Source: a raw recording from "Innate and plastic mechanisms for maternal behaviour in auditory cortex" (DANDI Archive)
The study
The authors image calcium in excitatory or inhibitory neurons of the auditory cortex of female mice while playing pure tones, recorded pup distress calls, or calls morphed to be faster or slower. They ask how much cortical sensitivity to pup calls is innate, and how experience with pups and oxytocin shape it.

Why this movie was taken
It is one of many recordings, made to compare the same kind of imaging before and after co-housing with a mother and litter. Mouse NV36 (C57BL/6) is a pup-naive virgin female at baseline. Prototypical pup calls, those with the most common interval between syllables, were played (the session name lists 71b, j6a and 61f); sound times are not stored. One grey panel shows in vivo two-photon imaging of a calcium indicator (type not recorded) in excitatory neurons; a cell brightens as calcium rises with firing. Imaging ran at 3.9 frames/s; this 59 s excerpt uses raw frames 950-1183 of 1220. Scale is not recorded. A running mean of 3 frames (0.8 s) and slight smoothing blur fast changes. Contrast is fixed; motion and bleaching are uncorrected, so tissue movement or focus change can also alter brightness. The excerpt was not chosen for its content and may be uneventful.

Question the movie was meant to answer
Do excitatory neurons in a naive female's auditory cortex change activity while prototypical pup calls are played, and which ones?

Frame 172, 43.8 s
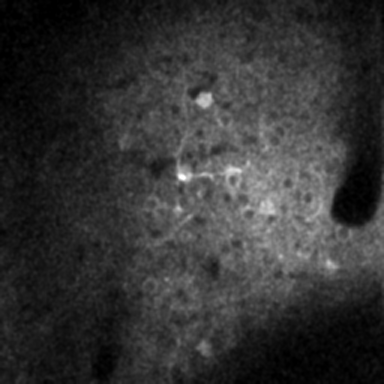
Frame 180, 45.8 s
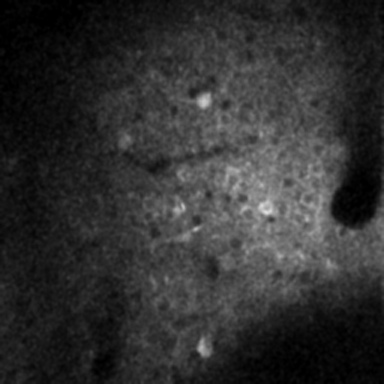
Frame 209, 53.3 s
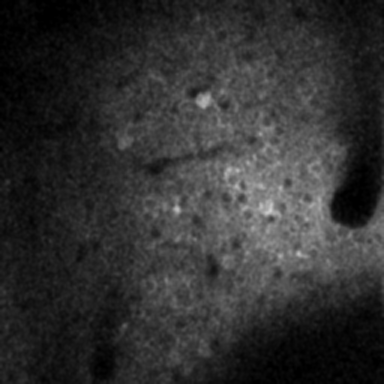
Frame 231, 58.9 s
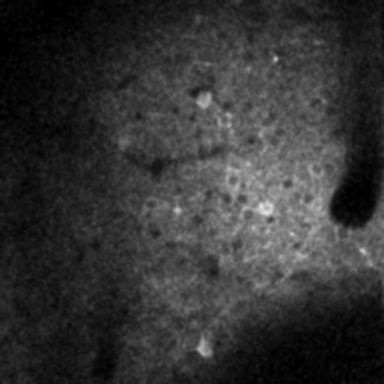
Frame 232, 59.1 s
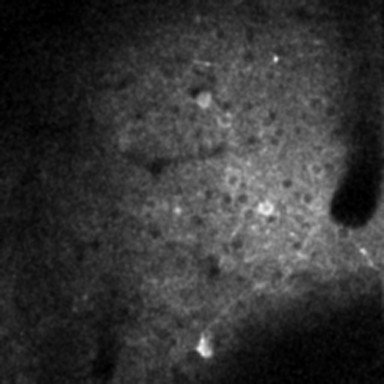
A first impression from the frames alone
Possible dendrite-only calcium event in the lower-border neuron, revealed by its later full firing. Seen: at 48.9 s a beaded oblique process and a compact spot near its lower end light up while the lower-border soma is faint and declining. At 58.9-59.1 s the same soma brightens strongly and a long thin dendrite becomes traceable along nearly the same path. The notes treated the 48.9 s set as scattered or of unknown origin. Inference: if the paths coincide, this dendrite loaded strongly with little somatic rise at about 49 s, then together with its soma at 59 s. That would separate local dendritic input from back-propagating spikes within one identified cell. A parallel neighbouring process is the main alternative, since the paths match closely but not perfectly by eye.

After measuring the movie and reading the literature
Two neighbouring nerve fibres mistaken for one dendrite
A beaded fibre flashed at about 49 s while a nearby neuron stayed quiet, but where the two can be compared best it lies 2-4 pixels beside that neuron's faint dendrite, so it probably, though not provably, belongs to another cell.

Two tests that could settle this cannot be run: there is no volume stack and there are no raw frames after the excerpt. What follows rests on one cell in one movie.

The first reader proposed that one neuron showed a calcium event confined to its dendrite at 49 s, then fired at 59 s and revealed the same dendrite. The flashes are real. In frames 191-197 a spot, a tail and a beaded segment brighten by 7.6 to 14.6 noise units, while the soma below keeps its slow decay. In frames 230-232 that soma rises steeply and a faint process appears. Drift is below one pixel, and local residual misregistration at most 0.25 px.

The link between them is not supported. The 59 s process stands above noise at only three of five places tested. At two of them, the beads, it lies 2-4 px to one side of the 49 s process; adding real noise to the 49 s profile reproduced such a shift in 0 of 83 trials at either. At the third, near (232,305), the two coincide. The 49 s set also includes a tail and a co-active shaft 45-75 px away that are not on the soma's dendrite. This suggests two fibres that touch or cross in the image.

Timing agrees but is weaker evidence. The spot and first bead fire again at frames 59-62 without the soma, and show no clear rise in five of five somatic events outside the early burst after background subtraction. However, without subtraction the spot rises slightly at 59 s (z 2.9), the second bead rises with the soma twice, and the soma's own dendrite is mostly undetectable in its other events. Silent beads therefore cannot prove a different cell. A thick process of another neuron followed its soma (r = 0.79), but a fine one only reached 0.43. At frames 17-19 soma and beads rise together, within a burst of up to 21 sites.

I put neighbouring fibres of two cells at about 80%, inferred from the offset. A local event somewhere in this neuron's own dendrites stays possible. Temporal averaging could not create the flashes, but single-plane imaging could create the apparent overlap, and the excerpt cuts off the 59 s event.

Nothing is left as new. Imaging of identified dendrites finds isolated events rare and warns that crossing axons mimic them (PMC6821494). Small flashes occur in five of five other movies by a rough detector; none tests this cell. The source paper could not be opened; its record does not mention dendrites.

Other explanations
(a) Dendrite-only calcium event on the traced dendrite of this neuron. For: soma truly silent at 49 s; paths coincide at 1 of 3 usable positions; fine dendrites of this cell are below detection in its other events, so silence of the beads then is not decisive. Against: displacement at both beads, 0 of 83 simulations each. About 6%.
(b) Local event in another branch of the same neuron beside the traced one. For: no z-stack, weak sensitivity to back-propagation. Against: the spot and bead1 show no clear response to the strongest somatic event (232; subtracted z 1.5 and 0.3, raw 2.9 and 1.1), and a distant shaft is co-active. About 12%.
(c) Motion, focus or noise. Against: shifts below 1 px, z 7.6-14.6, decay over several frames, repeat at frame 60. About 2%.

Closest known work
Nearest opened: PMC6821494 (passages read): soma and dendrites of L2/3 and L5 cells in mouse motor cortex. Isolated dendritic events without somatic activity exist but are rare; it warns that crossing axons and boutons "would otherwise appear as strongly independent dendrite or spine activity". Same: an apparent dendrite-only event and the confound favoured here. Differs: fast, high-resolution imaging of structurally identified cells. Left as new: nothing; this is one example of that known confound.
PMC6664352 (passages read): review of in vivo calcium signals, covering neuropil contamination and the difficulty of judging branch-specific signals.
PMC6974354 (not opened; abstract): L5 tuft signals highly coupled to trunk and soma in V1.
PMC8387235 (passages read): same behavioural paradigm, photometry in auditory cortex; no dendrite imaging in the passages seen.

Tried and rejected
A soma-seeded regression map was too noisy to trace the long dendrite, so event-difference images and perpendicular profiles were used. My first count, "displaced at 4 of 5 positions", was narrowed after a null test showed that only 3 of 5 are above noise at 59 s. Five silent bead responses to somatic events were first used as strong evidence; the same call shows the soma's own dendrite is mostly undetected in those events, so they now count as weak. Frame-17 co-activity was not used as evidence of one cell, because up to 21 sites are active then. Other NV36 movies: rec_15980925 is a different field by eye, and rec_15980947 shows neither structure active. A correlation map found a co-active shaft but no soma for the beads. The soma correlates only 0.19-0.38 with its own faint path.
Processing: the 3-frame mean and smoothing cannot create the flashes or move them sideways, but they blur onset order, could hide a somatic rise well below 1 s in size or timing, and make frames 231-232 non-independent. The excerpt ends during the 59 s event. Some bead or spot pixels reach the display ceiling of 255, which limits amplitude but hardly position; soma pixels do not (maximum 243). A single optical plane hides depth and could by itself produce the apparent overlap.

